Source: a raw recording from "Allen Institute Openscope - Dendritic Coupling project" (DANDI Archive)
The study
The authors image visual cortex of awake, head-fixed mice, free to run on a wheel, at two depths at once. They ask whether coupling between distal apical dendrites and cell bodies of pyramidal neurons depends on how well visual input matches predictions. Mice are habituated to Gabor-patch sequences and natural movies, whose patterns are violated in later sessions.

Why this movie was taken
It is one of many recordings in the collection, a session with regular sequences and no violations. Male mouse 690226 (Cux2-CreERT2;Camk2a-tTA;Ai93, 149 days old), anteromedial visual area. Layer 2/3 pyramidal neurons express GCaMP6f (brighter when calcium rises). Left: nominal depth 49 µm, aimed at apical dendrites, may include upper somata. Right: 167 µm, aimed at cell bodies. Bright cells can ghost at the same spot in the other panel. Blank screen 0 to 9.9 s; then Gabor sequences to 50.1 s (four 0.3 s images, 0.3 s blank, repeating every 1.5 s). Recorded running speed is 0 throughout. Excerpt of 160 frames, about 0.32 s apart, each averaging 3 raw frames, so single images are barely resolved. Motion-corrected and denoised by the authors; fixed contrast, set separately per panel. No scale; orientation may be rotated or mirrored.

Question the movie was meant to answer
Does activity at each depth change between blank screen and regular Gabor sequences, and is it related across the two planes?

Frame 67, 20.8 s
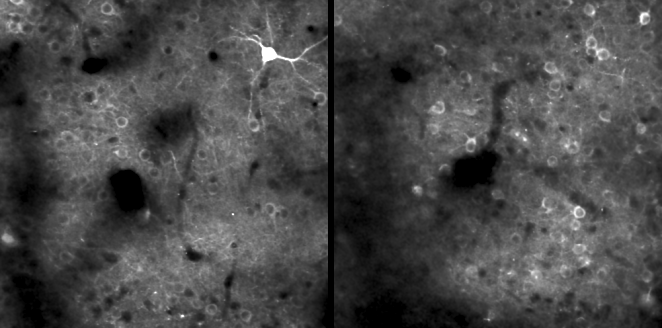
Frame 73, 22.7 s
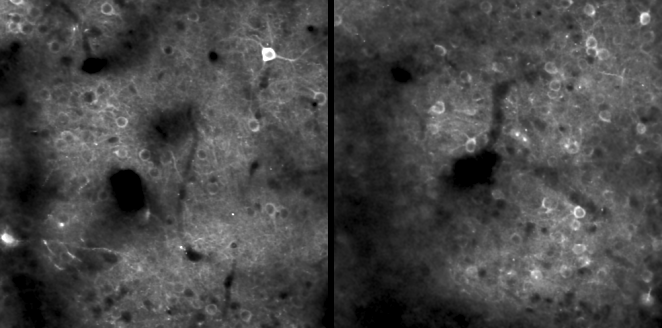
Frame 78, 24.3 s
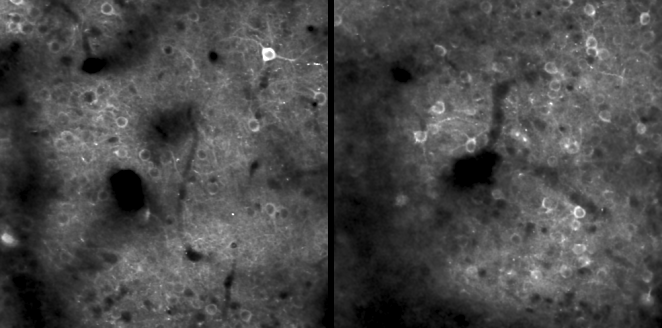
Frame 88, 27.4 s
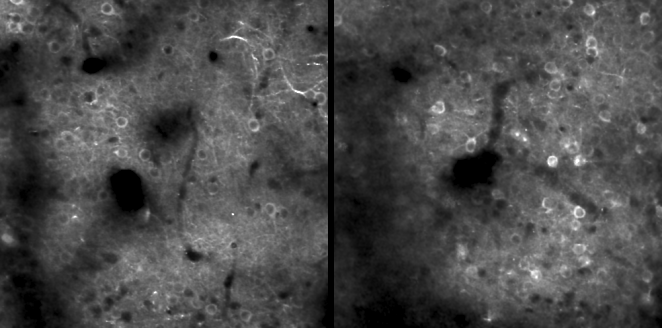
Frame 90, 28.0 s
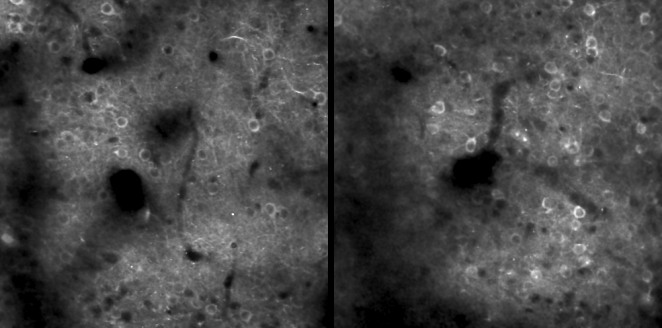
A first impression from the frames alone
A deep corner soma fires mainly while one particular shallow pyramidal neuron is active, suggesting a cross-depth pair. The deep soma's main episodes overlap the shallow neuron's. It is raised from 20.8 s (shallow burst 20.5-20.8 s), climbs from 30.3 s to a peak at 32.1 s (shallow rise 31.2 s, peak 31.8 s), saturates at 35.6 s in the same frame as the shallow burst, and flares at 39.4-39.7 s after the shallow rise at 38.8 s. The notes treat only the 35.6 s coincidence. The two somata lie at different lateral positions and both show cell bodies, so this is neither a ghost nor one cell cut twice. Shared visual or recurrent drive, or a direct connection, could explain it. The relation is one-sided: several shallow bursts (12.9, 14.8, 41.6, 47.9 s) have no noted deep partner, and the 30.3 s climb starts before the shallow rise. The pairing was picked after the fact from few events.

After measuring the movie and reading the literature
Two neurons overlap, but no special pair shown
In one 50-second clip a deeper mouse visual-cortex neuron often lit up close to the bursts of one shallower neuron, but matches this good turn up among many other cells in the clip, and the one usable repeat recording showed no match yet was too short to rule a real pairing out.

The decisive test, coincidence over the full session, could not be run, and two of three selection-corrected tests came out against the pairing. What follows rests on one 50 s excerpt with five deep-cell events.

Two layer 2/3 pyramidal neurons at different depths were said to form a pair: a shallow cell with visible dendrites (S) and a deeper cell body in the corner (D). Both are separate neurons; S's bleed-through copy in the deep panel sits at S's own position, not at D.

The observation is correct. D is silent on the blank screen, then fires near 21, 30-32, 35.6 and 39.5 s. Five of five large D onsets lie within 0.6 s of an S onset, though only two within one frame, and only three fall while S is already active. The traces correlate at 0.48, at the floor of both shift tests, and this survives removal of stimulus phase, trend and population mean. But four of eight main S bursts have almost no D response.

The step to a pair is not supported. Five of 47 soma-only cross-depth pairs are as well correlated, and the corrected p is 0.39. For D, another shallow spot matches better (p 0.22); only when starting from S is D exceptional (p 0.008-0.017). D also follows another deep soma equally well. Over half of deep ROIs in this clip have such a shallow partner, and two other clips of this mouse look alike; in two other mice such ROI pairs were at chance level. This clip has about three times more strong pairs than shifted data, so some shared activity may be real, although pieces of the same neuron inflate that count.

Both cells were found again in two other sessions. In the Gabor session 24 days earlier the correlation was 0.01. However, D fired three times, its largest event coincided with an S burst, and true coupling would have been detected only 38% of the time. So the pair is not refuted. In the natural-movie session the cells were too quiet.

Could processing produce it? Excerpting could: few events and a post-hoc pick are the main worry. Averaging three frames hides order within 0.3 s and widens coincidence; display clipping flattens bursts, but the dimmer ghost of S gives the same answer (0.55). The authors' denoising was not tested. Projection is not involved; crosstalk is very unlikely.

Seen: overlap. Untested: cause, direct connection, ensemble membership. Correlated pairs in mouse visual cortex are well known (PMC13012721). No paper I found reports this pair.

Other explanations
1. Real shared recurrent or ensemble drive between S and D, about 20%. For: 55 observed strong pairs vs 17-19 expected, although ROIs that are parts of one neuron inflate this; survives removal of trend and population mean. Against: neither cell follows the mean of the other deep ROIs (r 0.08, 0.03); not seen in rec_15985487 (low power).
2. Common Gabor phase as sole cause, about 2%. S rises are phase-locked here (0.60, p 0.0008) but D's are not (0.12, p 0.85); S's locking did not repeat in rec_15985487 (0.27, p 0.19). Phase removal leaves r 0.48.
3. Direct connection, about 2%. Untestable at 0.3 s. Correlation is nearly symmetric at one frame (0.46, 0.41) and skewed toward D leading at 3 frames (0.35 vs 0.15), which does not favour S driving D. Published connection probability is 1-6%.
4. Crosstalk, about 0.5%. S's ghost is at its own place (r 0.81); D is a ring soma with its own neurites.
5. Motion/focus, about 0.5%. Neighbouring cell -0.16, neuropil -0.34 with S.

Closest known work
Nearest: PMC13012721 (opened in passages), noise correlations between neurons in mouse V1 and higher areas, with a long positive tail and about 10-20% of same-tuning pairs high. Same: correlated neuron pairs, awake mouse visual cortex, two-photon. Differs: trial-based residuals over many pairs, not one upper/lower pair in area AM. Nothing of general biological interest is left as new; only the identity of this pair is unreported.
PMC8824465 (opened in passages): L2/3 excitatory connection rates 6% under 100 um, 1-4% at 100-200 um; slice data, no in vivo pair.
PMC10860604, PMC10192216 (opened in passages): same programme and similar stimuli, no cross-depth soma pairs.
PMC11640578 (not opened; abstract opening): a dual-plane method.

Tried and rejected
Tests the claim needs:
- Full-session coincidence: cannot be run (50 s excerpt), and is the decisive one.
- Selection-corrected pairing: failed soma-only (p 0.39) and D-side (p 0.22); passed S-side (p 0.008-0.017).
- Circular and cycle shifts: passed at their floor.
- Repeat on another day: no repeat, but only 38% power.
- Blank screen: D silent for 9.9 s, no test.
Rejected: crosstalk, phase alone, trend or population mean, one dominant episode. Controls: S with own dendrite 0.83, D with own neurite 0.43; S with its ghost 0.81.
Not used: a 0.82 correlation in the 32-40 s part of rec_15985487, because D has no event over 0.1 there and the window was one of three.
Caveats: S and D clip at the display ceiling; ROIs are not independent; the soma-only list was hand-chosen and left 4 shallow and 12 deep active somata; D's match in rec_15985487 is by local registration, r 0.64.

